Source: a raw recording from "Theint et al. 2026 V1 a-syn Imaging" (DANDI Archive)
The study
The authors inject primary visual cortex (V1) of Thy1-jRGECO1a mice with alpha-synuclein pre-formed fibrils, which seed aggregates like those of Lewy body dementias, or with a control solution, and image the awake animals through a cranial window over the following months to ask how the pathology affects spontaneous and visually evoked activity.

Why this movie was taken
It is one of many recordings, here spontaneous activity in front of a black screen 1 month after injection. The file does not say which injection this mouse received. Two-photon imaging of upper-layer V1, head-fixed. jRGECO1a is a red calcium indicator that brightens in neurons and their processes when they fire; it does not report aggregates. Left: fluorescence, fixed contrast. Right: same field, dF/F against each pixel's 30th percentile, smoothed, 0% (black) to +94% (white); faint flickering grain is photon noise. Raw rate 10 Hz, 4 frames averaged, so 0.4 s per frame; 59.6 s excerpt (raw frames 2085-2684 of 3000). Pixels 1.1 µm. Rigidly aligned in plane; motion in depth remains; bleaching uncorrected. No stimulus events. The picture may be rotated or mirrored.

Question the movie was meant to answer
Which cells or processes in this field change in fluorescence without visual stimulation, when, how often, and together or separately?

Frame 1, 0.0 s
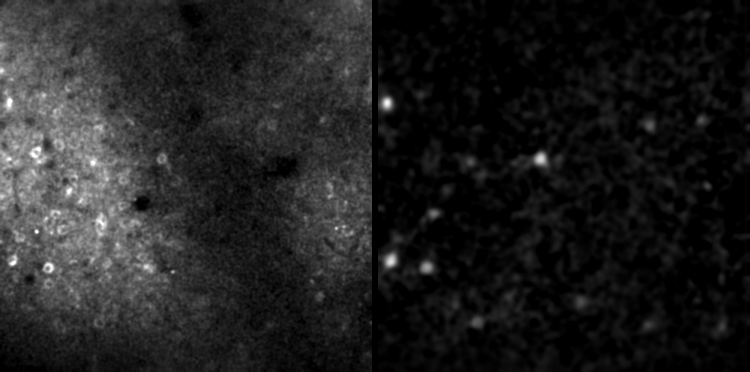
Layer 2/3 of visual cortex is a recurrent network of excitatory pyramidal cells, held sparse by inhibition, that keeps firing without visual input, driven by local connections, long-range input and arousal. Thy1 drives jRGECO1a mainly in pyramidal neurons [PMC6181368]. Spikes open voltage-gated calcium channels, and the indicator brightens within about 0.1 s. Once firing stops it fades quickly as calcium is pumped out, with a half-decay of about 0.1-0.2 s in visual cortex of other Thy1-jRGECO1a mice [PMC6181368] and 0.4 s after viral expression. A short burst can therefore fill one 0.4 s frame and be nearly gone in the next, while a signal held for several frames implies continued or repeated spiking. The somata appear as rings because the indicator fills the cytoplasm but is largely excluded from the nucleus; the haze between them is neuropil, the mixed dendrites and axons. Dark round gaps are probably vessels, and the broad dim band probably lies beneath a larger surface vessel or has weaker expression.

At this moment the network is sparsely active. A handful of cells stand well above baseline: two ring-shaped somata about 40 µm apart on either side of a small lower vessel gap, one more isolated soma, and a bright cell at the field's edge, with several weaker ones. The ring directly below one of the pair is quiet, as are most neurons and the neuropil. Whether these cells fired together is unknown, since their onsets precede the excerpt. Tiny bright puncta without raised dF/F may be indicator accumulated in lysosomes, as reported for jRGECO1a [PMC4846379]. The recording can test how this activity recurs, but not whether alpha-synuclein pathology shaped it.

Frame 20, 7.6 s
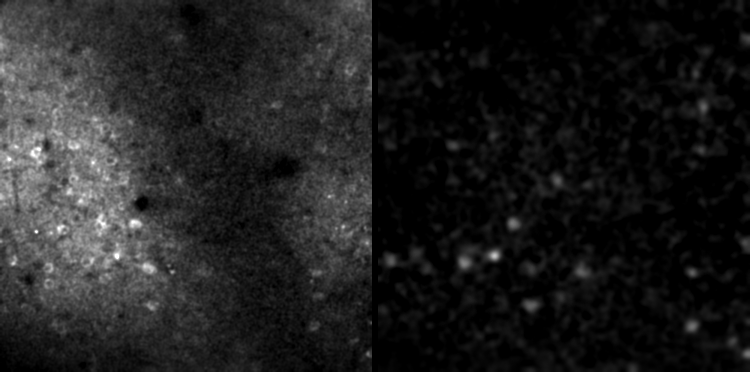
The network keeps firing sparsely, but the active set turns over within about a second. By 1.2 s the strongest starting cells had faded, as expected once bursts end and calcium is cleared, while another soma beyond the dim band burst at 0.8 s. The quiet ring directly below one of the two starting somata then took over at that spot: it rose weakly at 2.4 s, was clearly up from 4.4 s, peaked at 4.8-5.2 s and faded by 6.4 s, while the touching cell above it stayed low. These are two cells, about 18 µm apart, that need not fire together. The other starting soma rose at 5.6 s and burst again at 7.2 s on its own schedule. A soma beside the dark round vessel was active at 2.4 s, quiet in between, and has been active again since 7.2 s, now alongside a few nearby cells.

The neuropil rose faintly over much of the field at 3.6-4.0 s, with several close-lying cells at 4.0 s, dipped by 4.4 s, and fell below baseline everywhere at 6.8 s. These may be brief changes in shared input, perhaps tied to arousal, though movement in depth or changing light could mimic the diffuse part. So far, individual cells recur on their own schedules, with only loose local grouping.

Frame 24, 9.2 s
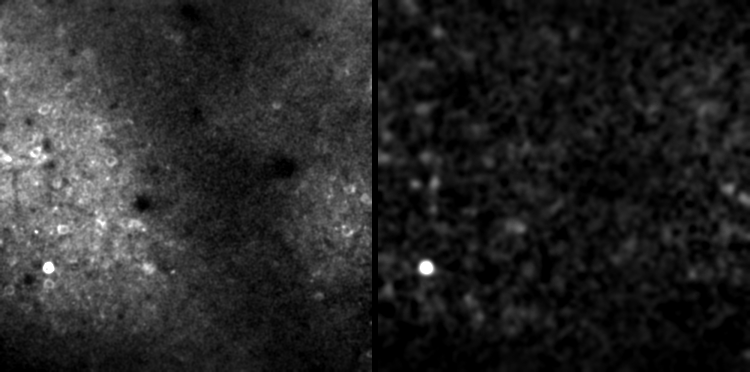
One pyramidal cell has now started a strong burst of its own, while the local group active at 7.6 s fell silent. That group was still raised but mostly weaker at 8.0 s and nearly gone by 8.4 s, leaving the field almost quiet. At 8.8 s the upper cell of the touching pair beside the small lower vessel gap, one of the somata active at the start, rose sharply to about 80% above baseline, and by 9.2 s it exceeded the top of the dF/F scale. Continued rise over two frames suggests sustained spiking, with calcium entering faster than it is cleared. Its ring now looks filled, probably because the display saturates.

The lower cell of the pair is only slightly raised, about 25% at 8.8 s and less by 9.2 s, and a spot just below it rose weakly and faded. Any shared input has so far brought only the upper cell to a strong burst.

The neuropil has also risen, by about 5-9% across the field. Rings outside the active cells keep their pattern, so weak shared excitation is a reasonable reading and a large depth shift is not.

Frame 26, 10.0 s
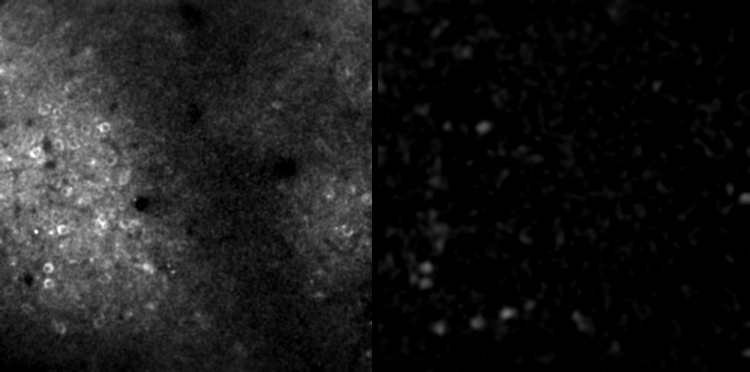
The single-cell burst has broadened into a brief, loosely synchronous episode involving a small, scattered set of pyramidal cells. At 9.6 s the lower cell of the touching pair brightened to about 75% above baseline, one to two frames after the upper cell began, along with another soma near the lower margin, one or two in the upper part of the dense region, and several cells at the far edge. That spread suggests shared input or recurrent drive to a subset; 0.4 s frames cannot show whether one cell drove another.

By 10.0 s all had dimmed to a third or less, as expected when spiking stops and calcium is cleared. The first burster's ring reappeared, supporting display saturation rather than nuclear filling.

The neuropil rose with this episode, most in the dense region and along its lower margin, and dropped across the whole field at 10.0 s. The rings of inactive cells and the vessel gaps hardly changed, so this is better evidence of shared drive than of movement in depth.

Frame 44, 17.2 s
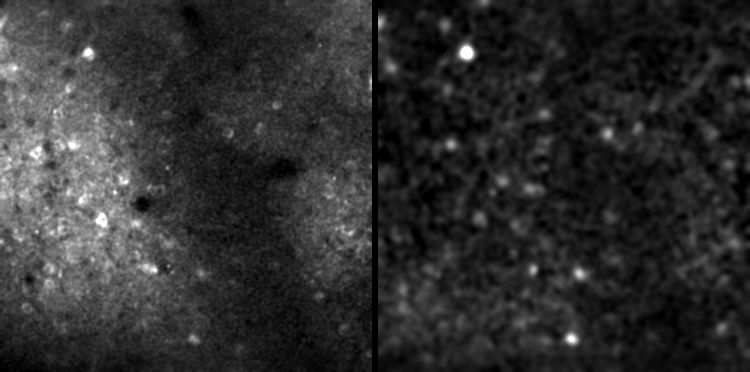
The network has gone from sparse, one-after-another firing to a broad rise, probably a mixture of real recruitment and brain movement. Until 16.0 s, small sets of pyramidal cells took turns: a soma beside the round vessel burst strongly at 13.6 s and had faded by 14.8 s, when two touching somata in the dense region were active together. By 16.0 s the field was almost silent.

Now one soma in the upper dense region exceeds the dF/F scale, many scattered cells are raised, including some in the dim band, and the neuropil is up nearly everywhere, most clearly along the lower margin. Shared input, such as an arousal-linked cortical or neuromodulatory signal, could do this. However, familiar rings have blurred, new ones have appeared and the vessel gaps have changed shape, so a depth shift probably contributes. In awake mice, movement often accompanies arousal, so the two may coincide; even the brightest soma could partly have moved into the plane.

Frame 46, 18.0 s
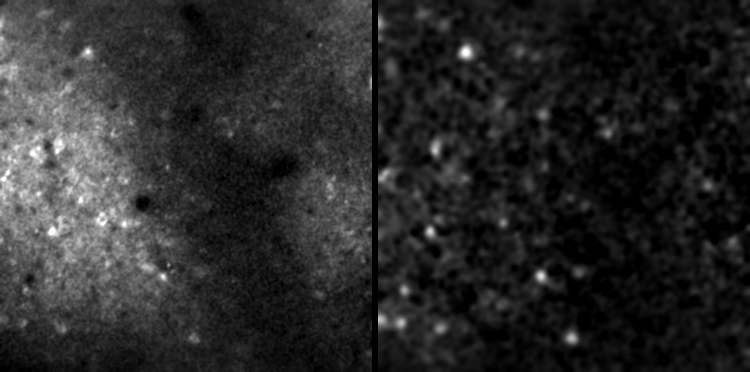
The broad rise is breaking up unevenly. Neuropil in the dim band and beyond it fell by about half or more by 17.6 s, while in the dense region it stays about 10% up, and most scattered somata have dimmed. A few pyramidal cells carried longer-lasting calcium signals. The soma in the upper dense region held above the top of the scale at 17.2 and 17.6 s and began to dim by 18.0 s, and one along the lower margin faded similarly. The familiar rings stayed altered through 18.0 s, so the depth shift was sustained; persistence alone therefore does not exclude it. These two cells, however, are fading while the tissue remains displaced, which favours real spiking. One soma in the dim band brightened further at 17.6 s, then dropped, so cells peaked at different times instead of firing as one.

At 18.0 s a different set appeared, including spots in the dense region and several along its lower edge. These could be newly recruited cells, but some spots have dark flanks or a crescent shape, as expected when a bright soma shifts against its baseline position. Motion probably explains part of this turnover, so it should not be read as a second synchronous burst.

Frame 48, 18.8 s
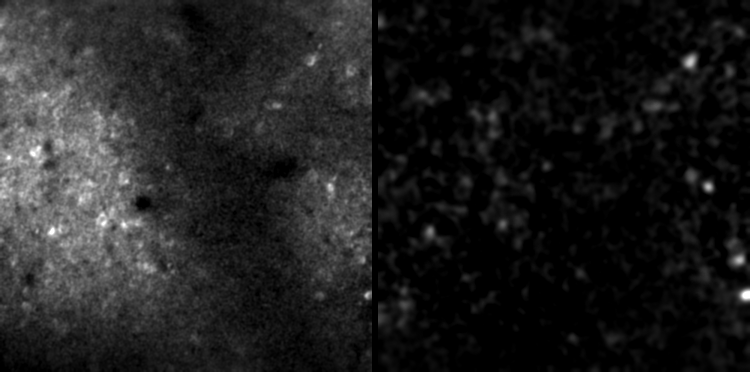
Activity has moved mainly to a few pyramidal cells on the far side of the dim band, while most of the 18.0 s set has gone quiet. At 18.4 s a soma near that edge exceeded the dF/F scale while its neighbour just below was already strong. By 18.8 s the first had dropped and the neighbour was the brightest, so they overlapped but peaked in turn, as cells with partly shared input and their own spiking might.

In the upper part of this side, a beaded diagonal line came into view at 18.4 s, and by 18.8 s a soma along it had brightened, with a thin process attached. The line is probably neurites or aligned cells, active or moved into the plane; nothing shows a signal travelling along it.

A dense-region soma appeared only at 18.4 s and had vanished by 18.8 s. The indicator is fast enough for a short burst to look like this, so its brevity does not show movement. The familiar rings do remain blurred, however, so the tissue is still displaced in depth, and that may have helped both this soma and the 18.0 s set to appear or disappear.

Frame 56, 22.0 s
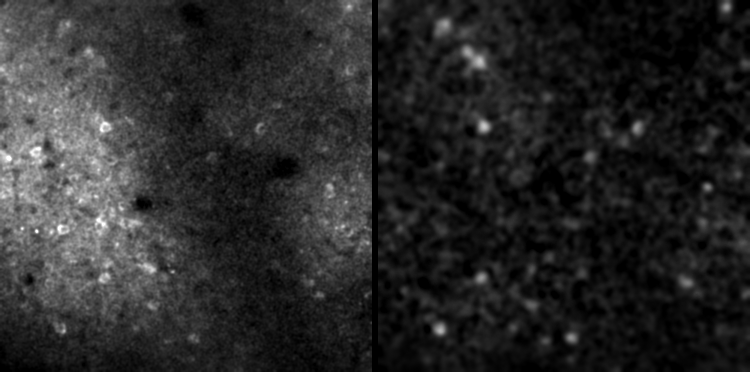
Spontaneous firing has passed through a near-silent pause and resumed in a different, scattered set of pyramidal cells. The far-edge neighbour stayed at the top of the scale through 19.2 s, when two adjacent dense-region somata also brightened, but all three were quiet by 20.0 s, along with nearly the whole field. A brief loss of shared excitatory drive could explain the lull, though neuropil fell with it and depth changes can lower both.

From 20.4 s cells returned one by one. By 20.8 s a lower-margin soma and two edge cells were strongly active; the edge cells soon faded, while the lower-margin soma and a ring beyond the dim band remained raised through 22.0 s, favouring sustained or repeated spiking. A second lower-margin cell had joined by 21.6 s, and a dense-region soma and an upper pair are bright now.

Neuropil has also risen modestly, consistent with growing shared input. However, rings and vessel gaps sharpened over this interval, so a lasting depth shift may have brought some cells into view.

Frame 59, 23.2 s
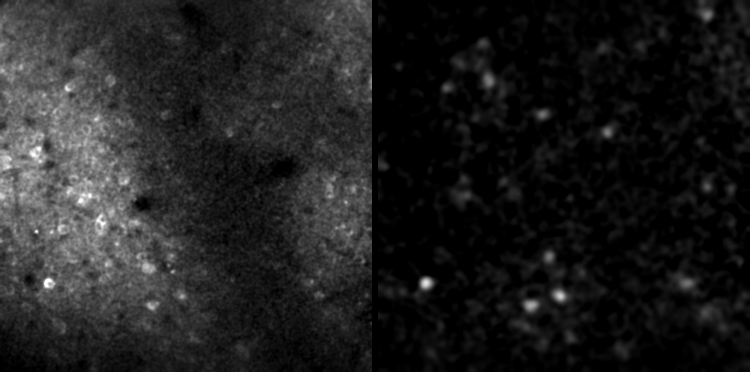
Activity has moved from the scattered 22.0 s set to a small group of pyramidal cells near the lower margin of the dense region. The earlier lower-margin soma faded over about a second, slower than calcium clearance alone, so it probably fired a few late spikes. The dense-region soma beneath the upper pair had largely dropped by 22.4 s, as a burst ending between frames would. A soma next to the round vessel rose only briefly.

Meanwhile the ring beside the small lower vessel gap, the lower cell of the touching pair, brightened in place: about 25% above baseline at 22.4 s, a little more at 22.8 s and near 70% now, which favours sustained spiking. Its upper partner stayed at baseline. Two neighbouring cells farther along this margin are also bright; one rose from 22.8 s, while the other had flickered weakly before. Partly shared local input could explain this staggered grouping.

Neuropil fell back at 22.4 s and stayed low, so the growing shared input I suggested did not continue. The rings of the upper dense region are still settling after the earlier depth shift, which may explain some of the turnover there.

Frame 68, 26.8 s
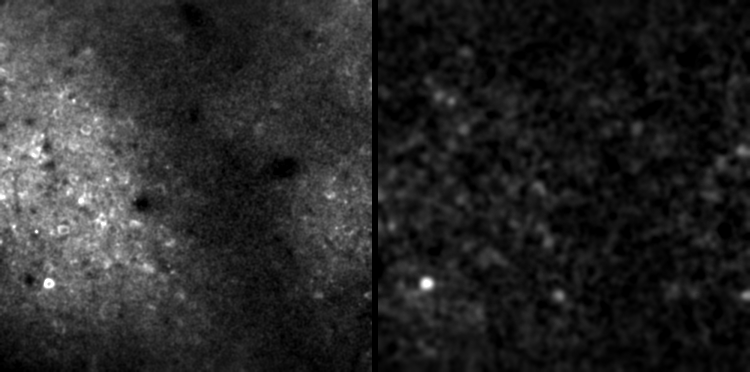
One pyramidal cell has become the most persistent source of activity here, while its neighbours came and went. The ring beside the small lower vessel gap stayed 50-70% above baseline through 25.2 s, dipped to about 27% at 25.6 s, and was near 75% again from 26.0 s, reaching about 90% and the top of the scale by 26.8 s. Because the indicator fades within a fraction of a second, such a plateau needs repeated spiking, and the dip and recovery in one place suggest two firing episodes. Of its two lower-margin companions, one had faded by 24.0 s and is weakly raised again now; the other brightened again at 24.4 s before fading, so any shared drive did not keep them in step.

On the far side of the dim band, another ring burst strongly at 24.0-24.4 s and was gone by 25.6 s, as calcium clearance predicts, while the rest of the field was mostly quiet. The upper dense-region soma that burst at 17.2 s, weakly raised again from 24.4 s, peaked at 26.4 s and faded quickly, as after a short burst.

Neuropil has risen faintly across the field since 26.4 s. Weak shared input is possible, but some rings changed at 26.8 s, so a depth shift could contribute.

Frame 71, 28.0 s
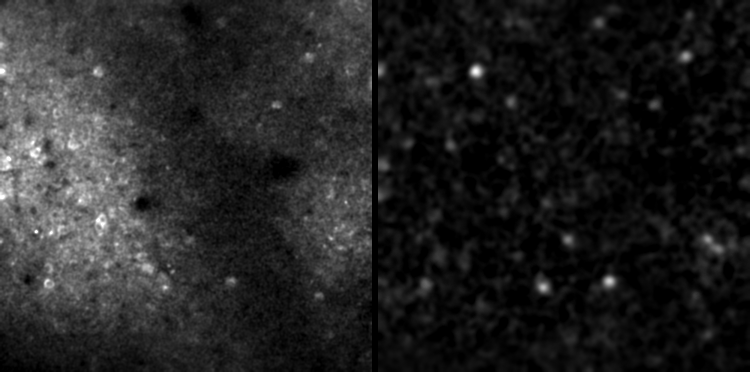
Activity has passed from the persistent pyramidal cell to a scattered set with staggered onsets. The ring beside the small lower vessel gap dimmed at 27.2 s, held at about 65% through 27.6 s and was down to about 30% by 28.0 s. That hold and fall suggests further spiking before calcium clearance won, and the cell has still not reached baseline.

A soma at the upper edge of the dense region jumped to over 90% above baseline at 27.6 s and is still there, while one in the lower dim band built from about 55% at 27.6 s to over 90% now. Between them and the fading ring, two almost touching lower-margin spots peaked in turn: one from 27.2 s, both at 27.6 s, mainly the other now. Both are visible in the same frame, so they are probably neighbours with partly shared input, though a small tissue shift could add to the handover.

A trio beyond the dim band flared together at 27.2 s. One cell fell at once, and the other two declined over the next one to two frames, which looks like a brief shared burst ending at slightly different times. Neuropil also fell by 28.0 s, and the faint 26.8 s rise did not grow into a network-wide event.

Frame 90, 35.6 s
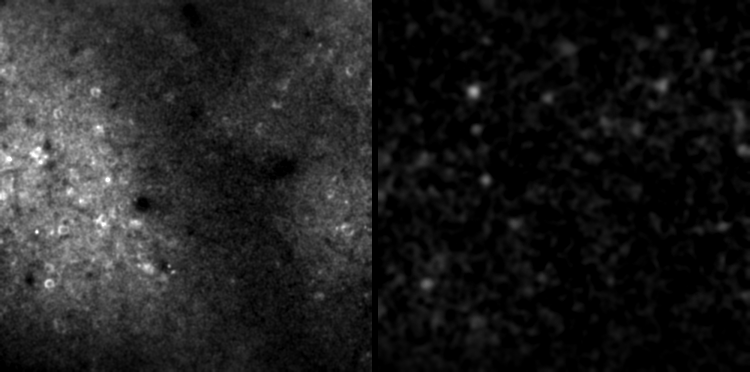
One pyramidal cell keeps dominating a sparse network. The ring beside the small lower vessel gap never returned to baseline here: it stayed 30-55% up between bursts, reached its strongest firing so far at 30.0-30.8 s, at about twice its baseline, then fell to about 30% at 32.0 s and rose to about 60% at 32.8 s and again at 34.8-35.2 s. Its ring looks filled at 30.4 s, probably from display saturation. With an indicator this fast, such a plateau means nearly continuous spiking with superimposed bursts, and its ring stays in view throughout.

Other cells fired separately. In the touching lower-margin pair, the upper spot took over again with its own strong burst at 28.4-29.2 s, then rose alone at 33.2 s. Beyond the dim band, single cells burst at 31.2-31.6 s and 32.0 s, and at 33.2-33.6 s a loose group of three or four brightened there. By 34.4 s the field was nearly quiet, and only a few weak cells have returned.

A dense-region ring was raised at 30.0-30.8 s and again at 32.8-33.6 s, rising and falling over several frames, while somata near the round vessel were up at 30.8-32.0 s and weakly near 34 s. The two overlap at 30.8 s, so separate firing explains them at least as well as two alternating depths.

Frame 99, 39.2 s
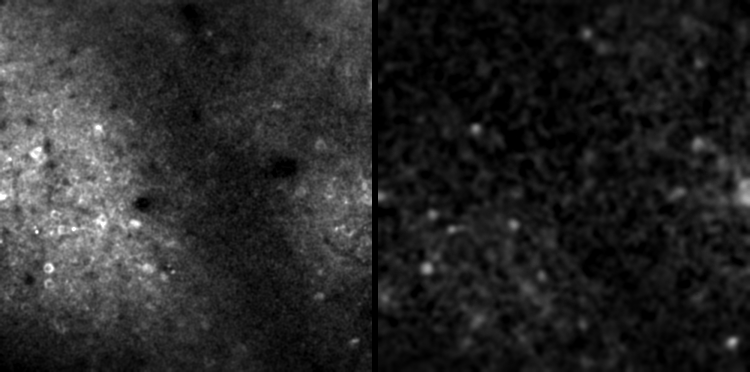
The most persistent pyramidal cell has burst again, and activity has then passed to the cell directly beside it. The ring beside the small lower vessel gap was at about 60% at 36.4 s, sank to about 20% by 36.8 s, and burst from 37.2 to 38.0 s at about twice its baseline. It halved at 38.4 s as firing stopped and calcium was cleared, and is near baseline now. Its upper partner rose to about 40% at 38.0 s, while the first was still at its peak, held there at 38.4 s, reached about 70% at 38.8 s and is already declining. Shared input with staggered spiking could explain this, as could excitation of one cell by the other, but in the earlier episode at 8.8-9.6 s the upper cell led, so the order is not fixed. Both rings stay in view and nearby rings keep their pattern, so a depth shift is a weak explanation.

Farther along the lower margin, one cell began to rise with the persistent cell at 37.2 s, peaked at 37.6 s and fell by more than half one frame later.

Neuropil has risen by 6-11% across much of the field, including the lower dense region, and two cells at the far edge have brightened into one wide patch. Modest shared input is possible.

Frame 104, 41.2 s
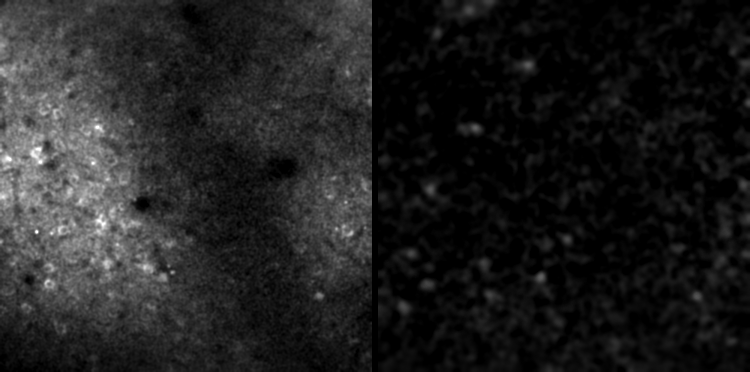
The network has produced a brief, local synchronous episode and then fallen almost silent. At 40.0 s five well-separated pyramidal cells in the densely labelled region were bright in one frame, each about 80-150% above baseline, while tissue beyond the dim band stayed quiet, suggesting shared or recurrent drive to a local subset. Rings of inactive cells kept their pattern through it, so movement is not needed to explain the coincidence.

The strongest, at the margin beside the tiny puncta, was weakly raised beforehand, stayed at the top of the scale through 40.4 s, then sank to a faint remnant by 41.2 s, as expected from a burst followed by calcium clearance. The soma at the near edge beside the small vessel gap, also weakly raised beforehand, peaked and faded in place. The upper dense-region soma and a near-margin soma fell within one frame, as short bursts do with this fast indicator.

At 40.4 s a soma beyond the dim band and another near the upper edge brightened, showing looser timing across the field. The persistent cell was only moderately raised, so it did not join strongly. The two far-edge cells of 39.2 s declined at their own rates, and one flared again at 40.8 s, so that patch was separate firing and not one passing shift.

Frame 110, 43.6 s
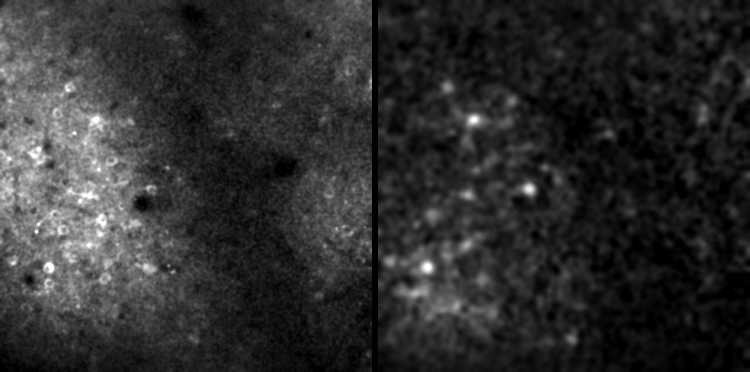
After about two seconds of near-silence, the network has moved into a broad activation of the densely labelled region, probably part recruitment and part brain movement. A few scattered somata raised at 41.6 s were mostly gone at 42.0 s, as after short bursts.

One dense-region pyramidal cell then brightened at 42.4 s and stayed raised until 43.2 s before fading, which favours sustained or repeated spiking. The persistent cell beside the small lower vessel gap burst at 43.2 s to about 60%. Now its touching upper partner is at the top of the scale while it has fallen to about 40%, a drop that ordinary calcium clearance can explain. The order repeats that of 37.2-39.2 s; shared, staggered input could explain it.

At 43.6 s an upper dense-region soma and one beside the round vessel also appear, with the neuropil up about 18% in the dense region and 24% along the lower margin, against 6% in the dim band and beyond. Shared or arousal-linked drive to this region is possible. However, rings changed abruptly between 43.2 and 43.6 s, when new rings and short processes appeared, so a depth shift, as at 17.2 s, probably inflates the apparent synchrony.

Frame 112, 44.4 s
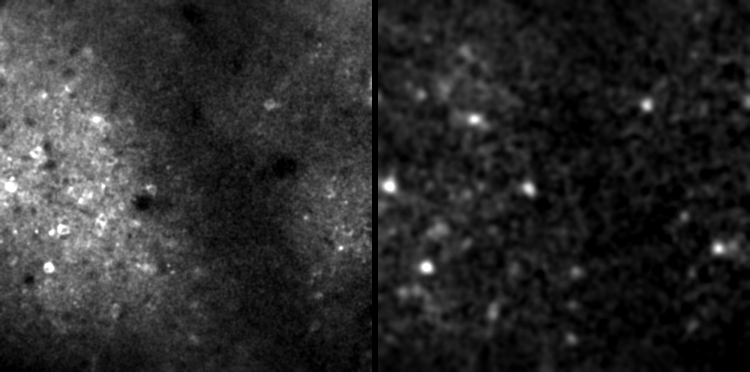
The broad activation continues in the dense region, with three pyramidal cells holding strong calcium signals: the upper dense-region soma, the one beside the round vessel, and the persistent cell's upper partner. All three stay bright through 44.4 s, at about 75-90% above baseline, which needs continued spiking with so fast an indicator. Neuropil in the dense region eased from about 18% at 43.6 s to 10% at 44.0 s but has since risen again, so the regional drive, if that is what it is, has not ended. The persistent cell itself declined steadily to about 10%, as calcium clearance predicts.

Other cells joined separately. A central dense-region spot peaked at 44.0 s and was gone by 44.4 s, while one soma beyond the dim band also flared for a single frame. Now a cell at the field's edge has jumped to the top of the scale, and two more beyond the dim band are bright. Widespread input with staggered spiking could explain this. Rings in the dense region are still shifting away from their earlier pattern, so a depth change may add to the abrupt appearances, although brief bursts would look the same.

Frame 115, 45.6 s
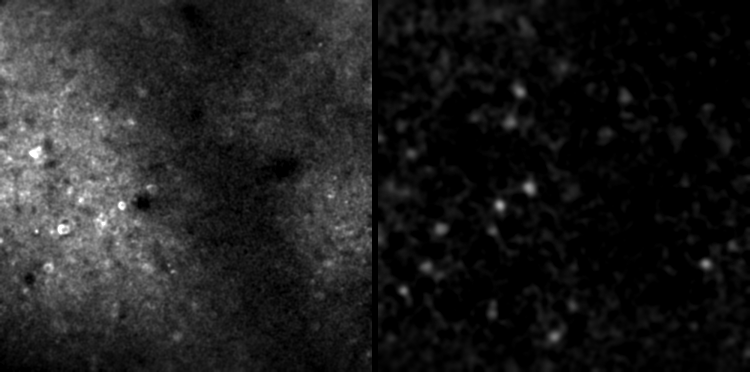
The loosely timed episode is ending, with one dense-region pyramidal cell bursting late as most others fade. The upper dense-region soma stayed bright through 44.8 s, weakened at 45.2 s and was nearly gone by 45.6 s, as expected once spiking stops and calcium is cleared; the persistent cell's upper partner fell similarly to about 30%. Meanwhile a ring just above that partner climbed from weak at 44.4 s to fill the display at 45.2 s, then fell sharply. Its rise in place over three frames favours real spiking, and its fall fits a burst that stopped.

The soma beside the round vessel is still raised at about 60%, after two seconds of activity, and a small ring across from it joined at 45.2 s. Two lower dim-band cells also peaked in turn, again suggesting only partly shared input.

The edge cell declined through 45.2 s in the ordinary way. The neuropil had stayed up, by about 12% in the dense region, until 45.2 s and dropped across the whole field at 45.6 s, together with most of the cells. Loss of shared drive would do this. The rings remain shifted from their earlier pattern but did not jump with the drop.

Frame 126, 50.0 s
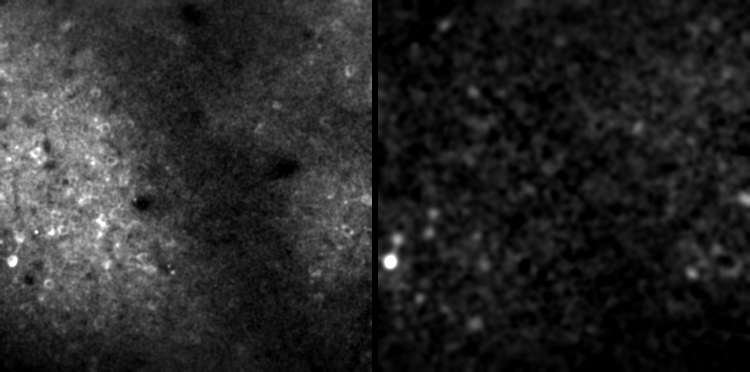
After one more strong burst the network wound down into a near-silent stretch, and now another pyramidal cell has broken the lull. At 46.0 s the persistent cell's upper partner jumped from about 30% to over 90% above baseline and faded over the next second, without the lower cell. The soma beside the round vessel faded slowly to baseline by 47.2 s, which suggests a few late spikes, and rose briefly at 48.4 s. A soma beyond the dim band built from 46.4 to 47.2 s while a far-edge cell, active from 46.8 to 47.6 s, and a lower dense-region pair also fired; all were quiet by 48.0 s.

At 49.2-49.6 s cells and neuropil were near or below baseline everywhere, as low as at 6.8 s. Rings and vessel gaps remained in view, so focus loss alone is a poor explanation; reduced shared drive is plausible.

At 50.0 s the soma at the near edge, on the other side of the small lower vessel gap, fills the display at more than twice its baseline, with a weaker spot just above it. It last burst at 40.0 s. The far-edge cell has also returned, and the soma beyond the dim band is faintly raised again. Neuropil has risen about 8-10% across most of the field, perhaps through returning shared input, but movement could contribute, and persistence is still untested.

